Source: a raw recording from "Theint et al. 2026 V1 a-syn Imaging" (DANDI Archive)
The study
The authors inject primary visual cortex (V1) of Thy1-jRGECO1a mice with alpha-synuclein pre-formed fibrils, which seed aggregates in neurons, or with a control solution. They image the awake mice through a cranial window over the following months, as a model related to Lewy body dementia.

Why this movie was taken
It is one of many recordings collected to compare spontaneous and visually evoked activity. It shows mouse 122, awake and head-fixed before a black screen, 7 months after injection, 72 µm deep in V1; fibril or control is not stated. Left: two-photon fluorescence of jRGECO1a, a red calcium indicator that brightens when neurons and their processes fire; it does not report aggregates. Right: same field, rise above each pixel's 30th percentile in this clip (black 0%, white +60%), smoothed; faint flickering grain is photon noise. Pixels 1.1 µm, each panel about 410 µm wide. The clip is a 59.6 s excerpt (raw frames 2087-2686 of 3000, 10 Hz), 4 averaged per frame, so 0.4 s per frame. Frames are rigidly aligned; depth motion remains. No visual stimulus. It was not chosen for its content and may be uneventful.

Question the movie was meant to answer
What spontaneous calcium activity, if any, occurs in this field, where, when and for how long?

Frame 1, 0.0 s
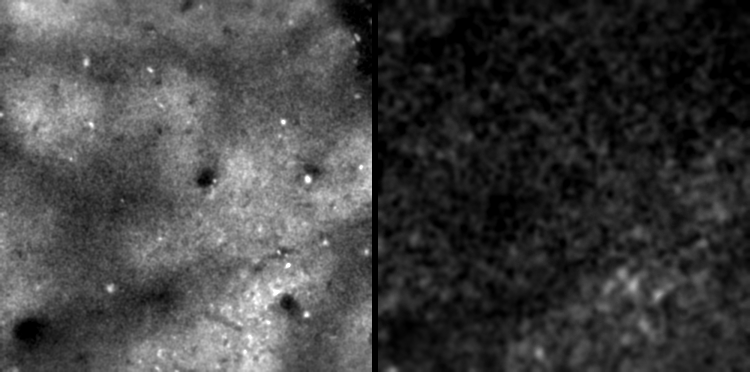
This is superficial visual cortex in an awake mouse. At 72 µm the plane lies in or near layer 1, where cell bodies are sparse. The fluorescent haze is therefore probably neuropil: apical dendrites of deeper pyramidal neurons, the main cells expressing Thy1-driven jRGECO1a [PMC6181368], mingled with axons. No ring-shaped cell bodies can be made out. The round dark holes are probably vessels crossing the plane, and the broad dim bands are probably shadows of vessels above. Small, steadily bright puncta could be processes seen end-on or indicator trapped in lysosomes, as reported in these mouse lines [PMC6181368], so brightness alone does not mean firing.

When these neurons fire, calcium enters through voltage-gated channels, and through NMDA receptors at active synapses. jRGECO1a then brightens quickly and fades fast: in cell bodies of Thy1-jRGECO1a mice half the signal is gone 0.1-0.2 s after a response ends [PMC6181368]. With the screen black, any activity should come from recurrent, long-range and arousal-related input. The wider study asks whether seeded alpha-synuclein alters such activity, but this clip, of unstated treatment, cannot answer that alone.

At the start most of the neuropil is near its baseline. A modest rise marks a cluster of small spots, spread over several tens of micrometres beside a vessel in the brightest neuropil. It probably reflects a few active dendrites or axons, though a slight depth shift in this textured patch could look similar.

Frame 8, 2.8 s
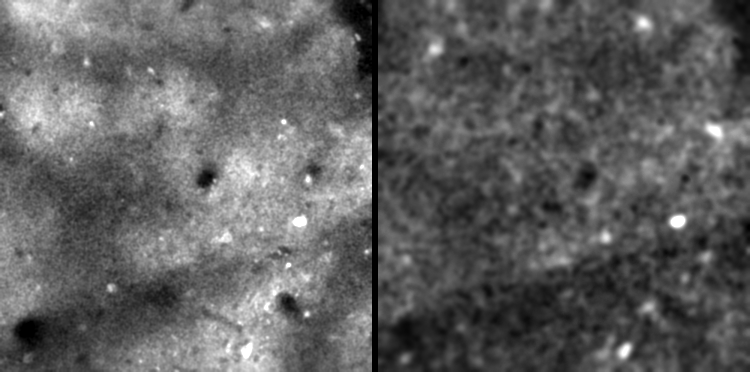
The neuropil falls quiet and then brightens across much of the field, probably because the mouse moves or becomes aroused, though the tissue is also shifting in depth. The early patch beside the vessel fades within about 0.8 s and the field is at its dimmest by 2.0 s. That decay suits a small calcium transient, without excluding motion.

A faint, diffuse rise starts at 2.4 s. By 2.8 s it is stronger over most of the neuropil, though weak in the patch that was active first, and several compact spots stand out. The largest, about 15 µm across, is faintly raised at 2.4 s and saturated at 2.8 s, and is big enough to be a cell body or a thick apical dendrite cut across. Calcium entry during spiking could light it this fast. However, some steady puncta dim and the fine texture of the whole field changes at the same moment, so structures from a neighbouring depth have probably entered the plane. These spots therefore cannot yet be counted as firing; firing and displacement may coincide.

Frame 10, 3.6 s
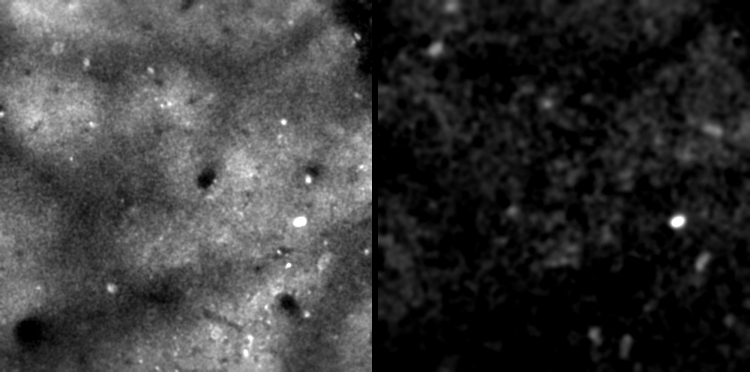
The diffuse neuropil signal collapses while one compact structure stays bright, so the two no longer follow the same time course. The haze weakens only a little to 3.2 s, then falls close to baseline across the field within the next 0.4 s. That is not too fast for calcium clearance, since jRGECO1a in cell bodies of these mouse lines loses half its signal in 0.1-0.2 s [PMC6181368], so the end of a shared volley could produce it. The fine texture is still the altered one of 2.8 s, so the fall is not simply the plane returning, although movement may contribute.

Faint ring-shaped profiles, roughly 10-15 µm across, appear by 3.6 s, including one near the bright body. They are probably neuronal somata, since the indicator carries a nuclear export signal and leaves nuclei dark. The plane may now reach cells near the layer 1/2 border, in which case their appearance marks displacement more than firing.

The largest body holds its place and stays saturated for at least 0.8 s, while the compact spot above it fades. Sustained spiking could keep its calcium high, but a bright cell or thick dendrite held in the shifted plane would look the same.

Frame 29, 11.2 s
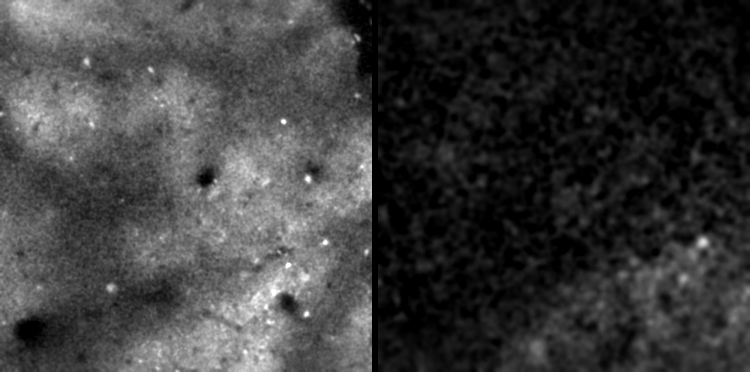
The compact body stays active for nearly 7 s, probably a soma driven by repeated bursts of spikes. Compared with the haze around it, it stays about 30-70% above its resting level in every frame from 2.8 to 9.2 s. It weakens at 7.2-7.6 s, when a ring about 10 µm across shows in its place, brightens again from 8.0 s and is close to rest by 10.4 s. The altered tissue texture of 2.8-3.6 s has faded by about 4.4 s, so a held, shifted plane no longer explains this brightness.

A second compact structure, about 145 µm away above the lower vessel shadow, flares at 4.0 s and weakens by 4.4 s, a plausible brief event.

At 4.8 s the whole haze sinks about 17% below its usual level and the body's signal against baseline nearly disappears with it, although the body still stands out from its surroundings. Steady puncta lose only about 7%, so uniform loss of light is not the whole cause. A lull in neuropil calcium or a depth shift probably contributes.

At 10.0 s, spots light up beside the vessel, in the neuropil patch that was active at the start, and others align obliquely, perhaps along a dendrite. They fade by 11.2 s, when diffuse signal and one compact spot mark the neuropil below the vessel shadow. At 6.0 s the rise was on the opposite side, so these are either separate local inputs or tilt and shadow changes.

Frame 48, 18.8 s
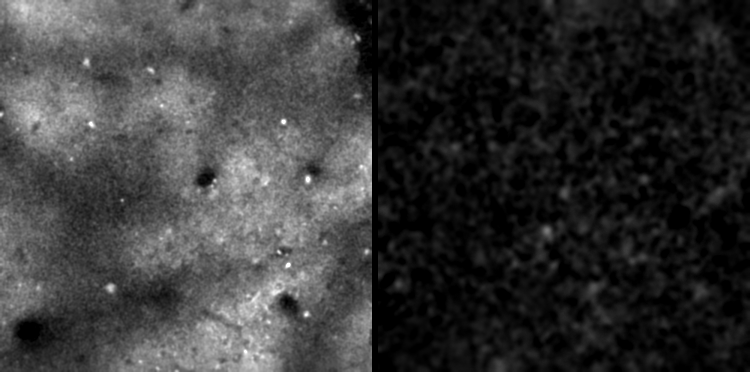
A second small cell body probably fires here, while the surrounding neuropil mostly stays near baseline. It lies about 22 µm from the body that was active until 9.2 s, just above a small vessel. It begins to rise at 14.0 s, peaks at 14.4 s as a ring about 10 µm across, and holds about 50-60% above its resting level to 16.0 s. It fades by 16.8 s, brightens once more at 17.2 s and is gone by 18.8 s. A plateau of about 1.6 s outlasts indicator clearance after one brief burst, so repeated spikes are likely. The first body shows only a faint ring, brightest at 14.0 s, so the two are separate sources.

Other small structures light one after another, as sparse firing or local dendritic calcium entry would produce. The compact spot below the vessel shadow fades by 12.4 s, when a small rounded profile lights in a neuropil patch across the field and is gone by 13.6 s. An elongated process about 70 µm from the second cell body is raised from 16.0 s, brightest at 17.6 s, then a faint streak, probably a dendrite or axon lying in the plane. Another spot, lit at 13.6 s, returns weakly at 17.6 s.

The diffuse rise at 13.6 s and the regional dimming at 15.2 s could be shared neuropil activity or motion. Brief depth shifts could still mimic the single-frame spots.

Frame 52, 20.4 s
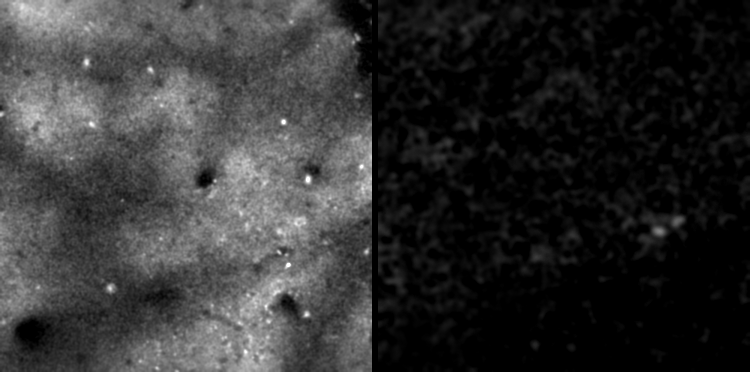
After a near-silent moment at 19.2 s, the second small cell body lights again, at the same place as during 14.4-16.0 s, probably as a new burst of spikes lets calcium in. It is raised at 19.6 s, stronger at 20.0 s, when it shows as a ring, and still lit though weaker at 20.4 s. Two smaller spots about 40 µm apart, in the neuropil at the field's lower edge, follow the same course but are nearly gone by 20.4 s. Their shared timing suggests a common input, though tissue movement could also couple them. Holding position for at least 0.8 s while the surrounding haze quiets favours real transients.

The last frame is less certain. The lower neuropil drops below baseline, and a ring about 10 µm across appears beside the active cell, where the long-active body of 2.8-9.2 s lay. That ring is probably the first soma coming back into view, by a slight rise in its calcium or a small displacement, so it cannot be read as activity spreading from its neighbour.

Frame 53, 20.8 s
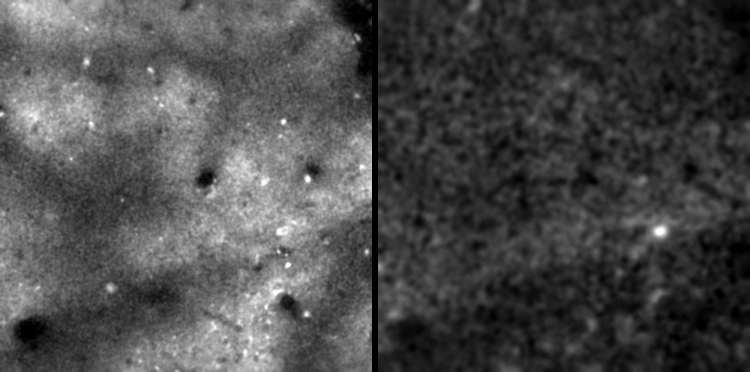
The second small cell body brightens again at the same spot, probably as renewed spiking lets more calcium in. It had weakened by 20.4 s and now saturates, while the fluorescence image shows an elongated profile about 10 µm long there. The surrounding neuropil also returns from below baseline to slightly above it, but this structure rises far more than the haze. Still, the 20.4 s dip may have been the structure partly leaving the plane, so this could be one continuing transient rather than a second burst.

The ring beside it, at the site of the first body, fades within the same 0.4 s. Clearance in these mice can be that fast, so a brief small event and a profile moving through the plane are both possible. The two spots at the lower edge do not recover with the bright structure, weakening the case for a lasting shared drive. A faint spot nearer the central vessel is new, but a single frame cannot establish firing.

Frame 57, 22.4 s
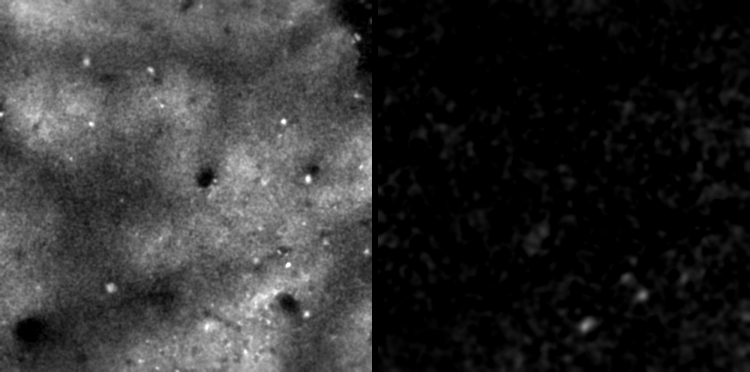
The second small cell body loses its calcium signal, and separate small processes light up as the wider neuropil dims. The cell weakens sharply by 21.2 s and has almost gone by 21.6 s, a pace jRGECO1a clearance can easily follow. A faint ring reappears beside it at 21.6 s, at the site of the first body, so weak activity there or a small displacement may accompany the fall.

A spot beside the lower vessel is lit from 21.2 s, holds its place to 22.0 s and is nearly gone by 22.4 s. Another, across that vessel, lights at 22.0 s, and a third, farther along the same oblique line, at 22.4 s. A dendritic spike would cross this distance in milliseconds, so these are more likely separate activations, or tilting tissue exposing them in turn. A fourth, in the mid-field neuropil, flares at 21.6 s and fades.

By 22.4 s most neuropil is below baseline, through falling neuropil calcium or motion. Spots rising against that fall are the better candidates for firing.

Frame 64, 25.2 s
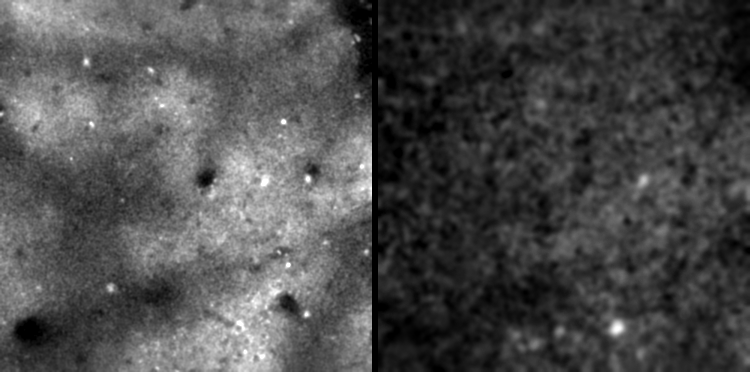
The cortex passes through about 1.5 s of near-silence, then the neuropil brightens broadly and a few small structures light up in turn. The spots along the oblique line at 22.4 s are gone by 22.8 s, which jRGECO1a clearance in these mice can match, so they may have been brief events or tissue briefly exposed.

From 24.4 s a diffuse rise spreads over most of the neuropil, weaker in its lower part at 24.8 s, and lasts at least 0.8 s. The fine texture of the tissue stays within its usual range, so shared input onto many dendrites and axons is plausible. Arousal is one candidate, although in darkness most excitatory cells of mouse V1 did not respond to locomotion [PMC5030095]; a small depth shift or easing shadow remains possible.

A small profile nearly midway between the two upper vessels stands out at 24.8 s and strengthens by 25.2 s. It is not the cell active around 20 s, which lies about 58 µm away and shows no comparable rise. A spot above the lower vessel lights at 24.4 s and fades by 25.2 s. The brightest spot, in the lower neuropil, is new at 25.2 s. It lies among small ring-like profiles, so it may be a small soma beginning to fire or one shifted into view.

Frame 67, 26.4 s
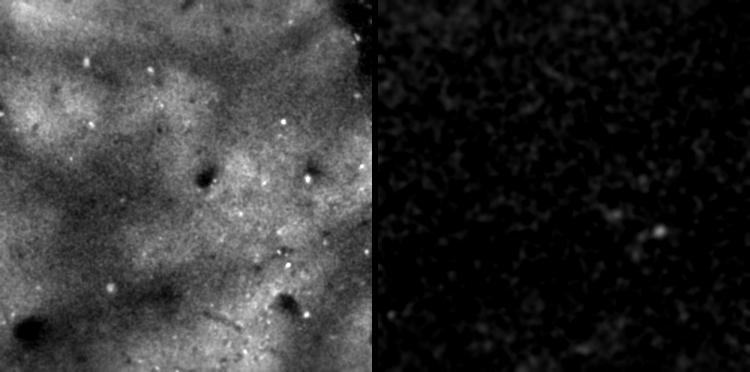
The small structure in the lower neuropil loses its calcium signal in steps, as expected when firing or local dendritic entry winds down. Brightest at 25.2 s, it is weaker but in the same place at 25.6 s, faint at 26.0 s and gone by 26.4 s. That graded course makes real activity likelier than I allowed in the last note, although the haze around it also falls.

The small profile between the two upper vessels keeps much the same contrast against its surroundings from 24.8 to 26.4 s. Its apparent flicker therefore mostly follows the haze, and it gives little evidence of firing.

By 26.4 s nearly all the neuropil is below baseline. The second small cell body, quiet since 21.6 s, rises against this fall at the same place as at 14.4 and 20.8 s, about 35% above its resting level. That makes a third bout of spiking more likely than displacement. Fainter spots within about 50 µm appear with it; these may be active branches, but one frame cannot exclude displacement.

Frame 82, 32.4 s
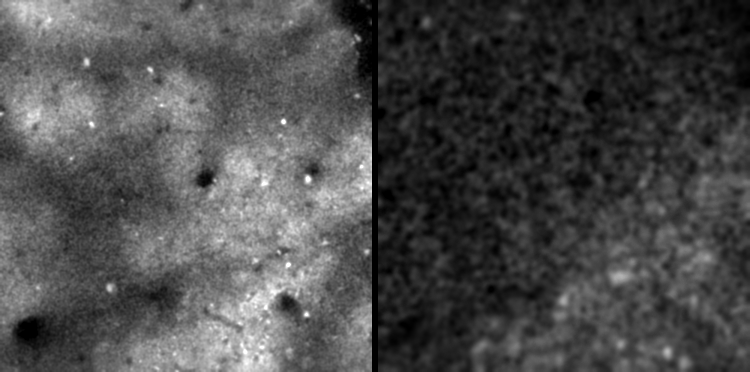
The second small cell body clears its calcium. About 35% above rest at 26.4 s, it falls to 25% at 26.8 s, leaves a faint, slightly elongated trace at 27.2 s although the haze around it has risen, and is gone by 28.0 s. This takes longer than indicator clearance alone, so spiking probably tapers off rather than stopping at once. Its fainter neighbours are not seen again.

Sparse flashes then move from place to place. Two spots, one toward the field's side and one in the lower neuropil where a structure fired at 25.2 s, are lit at 29.6 s; a compact one at the lower edge is brightest at 30.4 s. A streak at 30.4 s and a spot at 31.2 s both border the lower vessel, where a slight shift of its wall could mimic active processes.

By 32.4 s the neuropil brightens broadly, most in its lower part, with several spots. The fine texture stays close to its usual range, so shared neuropil input is plausible, though a small depth shift cannot be excluded.

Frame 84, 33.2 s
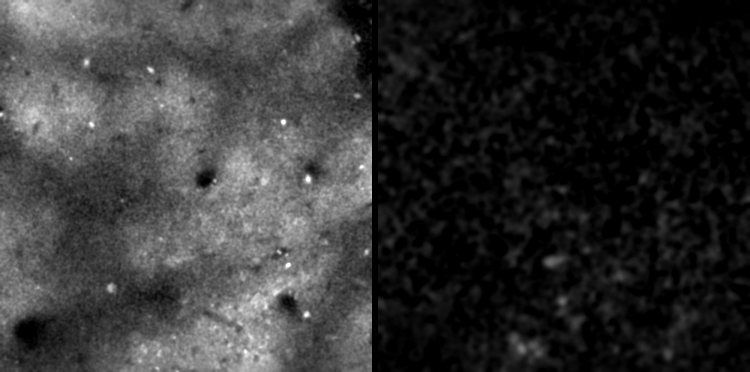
The broad neuropil rise collapses within 0.8 s, while a few small structures keep or gain signal. By 32.8 s the lower neuropil has faded and the haze is more even; by 33.2 s most of the field is near or below baseline. The tissue texture stays within its usual range, so falling neuropil calcium is at least as likely as a changed plane.

The small profile between the two upper vessels brightens at 32.8 s, visible in the fluorescence itself. By 33.2 s its rise above baseline is weak, although it still stands out somewhat from the dimmer haze. A brief event is possible, but a weakly lit profile in a rising and falling haze would look similar.

A process just above the lower vessel shadow is a better candidate for firing. It lights at 32.8 s and by 33.2 s is an elongated streak, although its surroundings have dimmed. A structure at this place also flared at 4.0 and 14.8 s, so it is probably repeatedly active. A faint cluster near the lower edge also stands out at 33.2 s, too briefly sampled to call firing.

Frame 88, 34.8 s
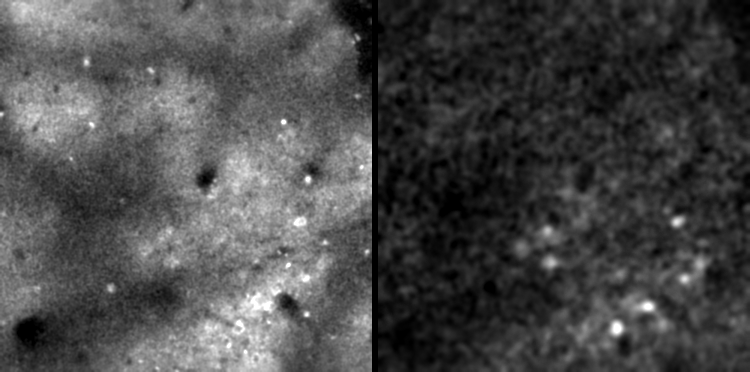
Individual processes clear their calcium through a near-silent second, and then several small cells brighten together. The streak above the lower vessel shadow is dimmer at 33.6 s and gone by 34.0 s, as expected after a brief local event. Meanwhile a spot lights at 33.6 s in the neuropil patch on the far side of the field, where a rounded profile lit at 12.4 s, then fades stepwise through 34.0 s to a trace at 34.4 s. Held in place against quiet haze, it is the best candidate here for a small process or cell firing.

The first small cell, bright from 2.8 to 9.2 s, shows weakly at 33.6 s and then reappears clearly at 34.8 s as a ring, about 45% above its resting level.

At 34.8 s the neuropil brightens broadly and many spots appear together. In the fluorescence several are rings about 10 µm across, probably somata with indicator-free nuclei, mostly in the lower neuropil. The fine texture of the rest of the tissue hardly changes, so a large jump of the plane is unlikely and shared activity is plausible, but a shift of a micrometre or two could still expose some of these cells.

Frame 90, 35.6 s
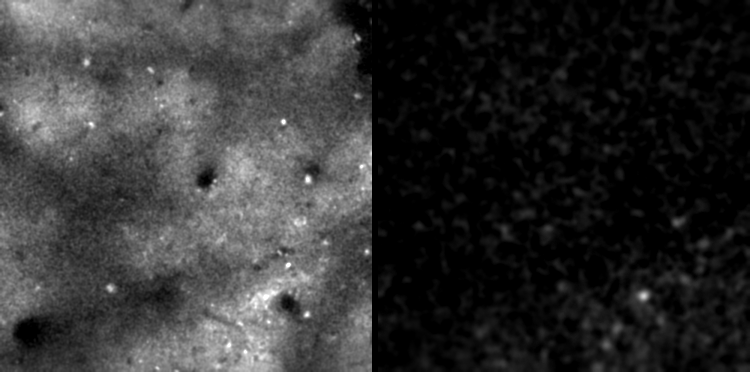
The first small cell, the one active from 2.8 to 9.2 s, probably fires briefly and then loses most of its calcium signal. Its brightness increases to saturation at 35.2 s just as the surrounding haze collapses, so the field-wide dimming cannot explain its rise. In the fluorescence it is ring-like at 34.8 s, solid at 35.2 s and a faint outline at 35.6 s, which makes a small soma likelier than a dendrite. Very bright cytoplasm can hide a small dark nucleus, and a plane slipping from nucleus to cytoplasm could also fill the ring. The fall over 0.4 s is within the reach of jRGECO1a clearance, so displacement is not needed to explain it.

Two of the spots that lit at 34.8 s, one in the lower neuropil and one above the lower vessel, are weaker in place at 35.2 s, and the lower one is a trace at 35.6 s, so some of those cells were probably active after all. Beside the lower vessel, a spot gives way to a diffuse patch and then to a different spot about 10 µm away, which could be neighbouring cells or shifting tissue. Elsewhere the neuropil is at or below baseline by 35.6 s.

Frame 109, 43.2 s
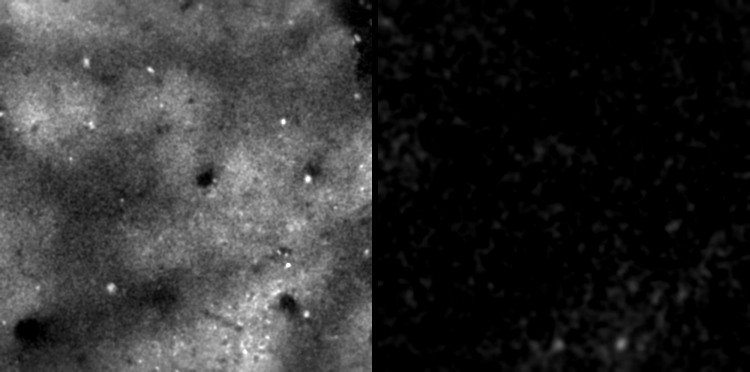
The first small cell probably fires again, one of its clearest bouts since the long one of 2.8-9.2 s. Near rest at 40.4 s, it is saturated from 40.8 s as a solid profile in the fluorescence itself, stays about 60-85% above its resting level to 42.4 s, and has nearly faded by 43.2 s. It stays lit at 41.6 s, when the whole haze drops about 10% below its usual level, so a general brightness change cannot explain it. The tissue texture is normal as it lights, unlike at 2.8 s, which favours spiking over displacement. At least 1.6 s of high signal suits a train of spikes followed by clearance.

A fainter process near the field's side, beyond the upper vessel, is lit during the same bout, as it was at 2.8-3.6 s, perhaps through shared input.

A spot in the lower neuropil flares at 37.6-38.0 s where small structures also lit at 25.2 and 34.8 s, so a small soma there is probably repeatedly active. The field-wide dimming at 39.2 s and the oblique-edged dimming at 42.0 s, parallel to a vessel shadow, could be motion, shadow changes or quieter neuropil. By 43.2 s only two weak spots near the lower edge stand out.

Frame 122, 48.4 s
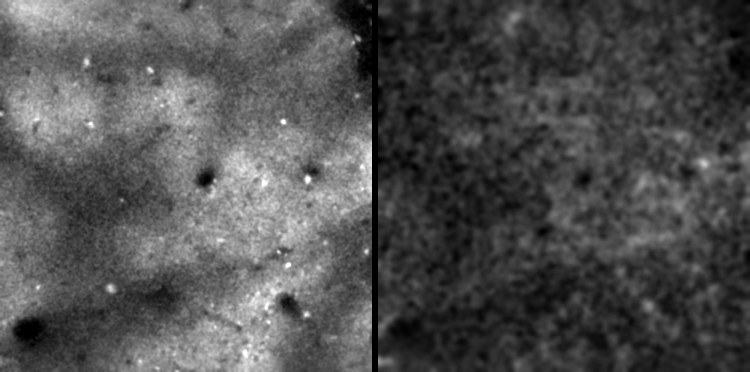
The first small cell probably fires once more, and later the whole neuropil brightens abruptly. After a faint phase around 44.0 s, the cell is modestly raised from 44.4 to 45.6 s, when a second small spot shows about 17 µm away. It saturates at 46.0 s, about 65% above its resting level, although the surrounding haze stays near or below baseline. It is weaker at 46.4 s, faint at 46.8 s and nearly gone by 47.2 s. This peak and graded fade suit a short train of spikes, and the tissue texture is normal throughout, so displacement explains it poorly. The two lower-edge spots are gone by 44.0 s.

By 47.6 s almost all the tissue is about 10% below its usual level, and 0.8 s later about 10% above. The fine texture stays within its usual range through this swing, so shared neuropil activity is plausible, perhaps with movement or arousal, although a small depth shift cannot be excluded. The first cell stays dark in the rise at 48.4 s. A small profile midway between the upper vessels becomes visible then with only a weak rise. The brightest spot borders a vessel and is seen only once.

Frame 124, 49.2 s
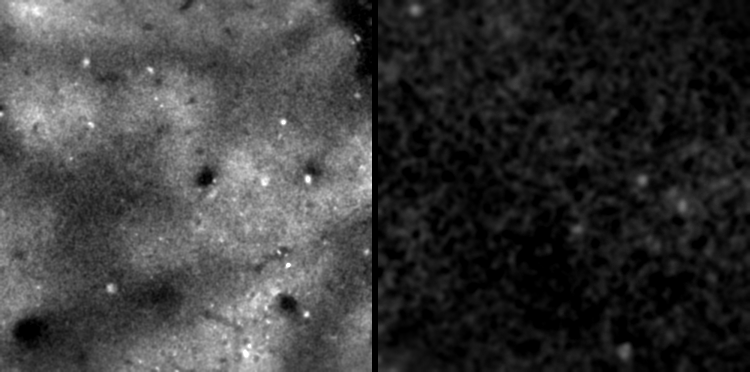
Several small structures hold calcium signal while the neuropil rise collapses, so sparse local activity probably outlasts the broad event. The haze weakens by 48.8 s, most in the lower neuropil, and nearly everything is near or below baseline by 49.2 s. jRGECO1a in these mice can fade this quickly, so the end of a shared neuropil event is as likely as displacement.

The small profile midway between the upper vessels stands out at 48.8 s and keeps its contrast at 49.2 s although the haze has faded. A modest calcium rise would fit, but it is weak and could reflect a small shift. The first small cell, about 58 µm away, shows no rise in either frame. A process below the central vessel lights at 48.8 s and weakens in place by 49.2 s, while a spot in the brightest neuropil near the field's corner persists through both moments. These are plausible brief transients.

Two further spots, below the neighbouring vessel and near the lower edge, stand out only at 49.2 s, too briefly to call firing. The vessel-border spot from 48.4 s leaves a trace at 48.8 s, so fading calcium remains possible there.

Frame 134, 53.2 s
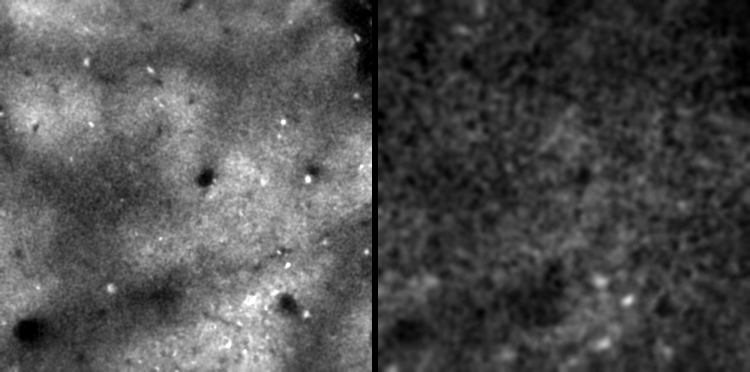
Firing becomes very sparse for about 3 s, then the neuropil brightens broadly again, perhaps through arousal, movement or shared input. The small profile between the upper vessels loses its signal by 50.0 s, as do the processes lit with it. That could be calcium clearance, but nearly all the tissue falls below baseline at the same moment, so a change in the haze or the plane may contribute. A weak spot near the lower edge at 50.0 s lies about 17 µm from the one at 49.2 s, so it is probably a different process.

The haze recovers slightly at 51.2 s and sinks again. Against it, two small structures about 115 µm apart near the lower edge light at 52.4 s and are still weakly lit at 52.8 s, as brief events would be.

By 53.2 s most neuropil is above baseline and three spots stand out in the lower neuropil. The tissue texture stays within its usual range, so these may be active cells or processes, though a small depth shift is not excluded. Both larger cells of earlier bouts stay at rest throughout, so the broad rise does not recruit them.

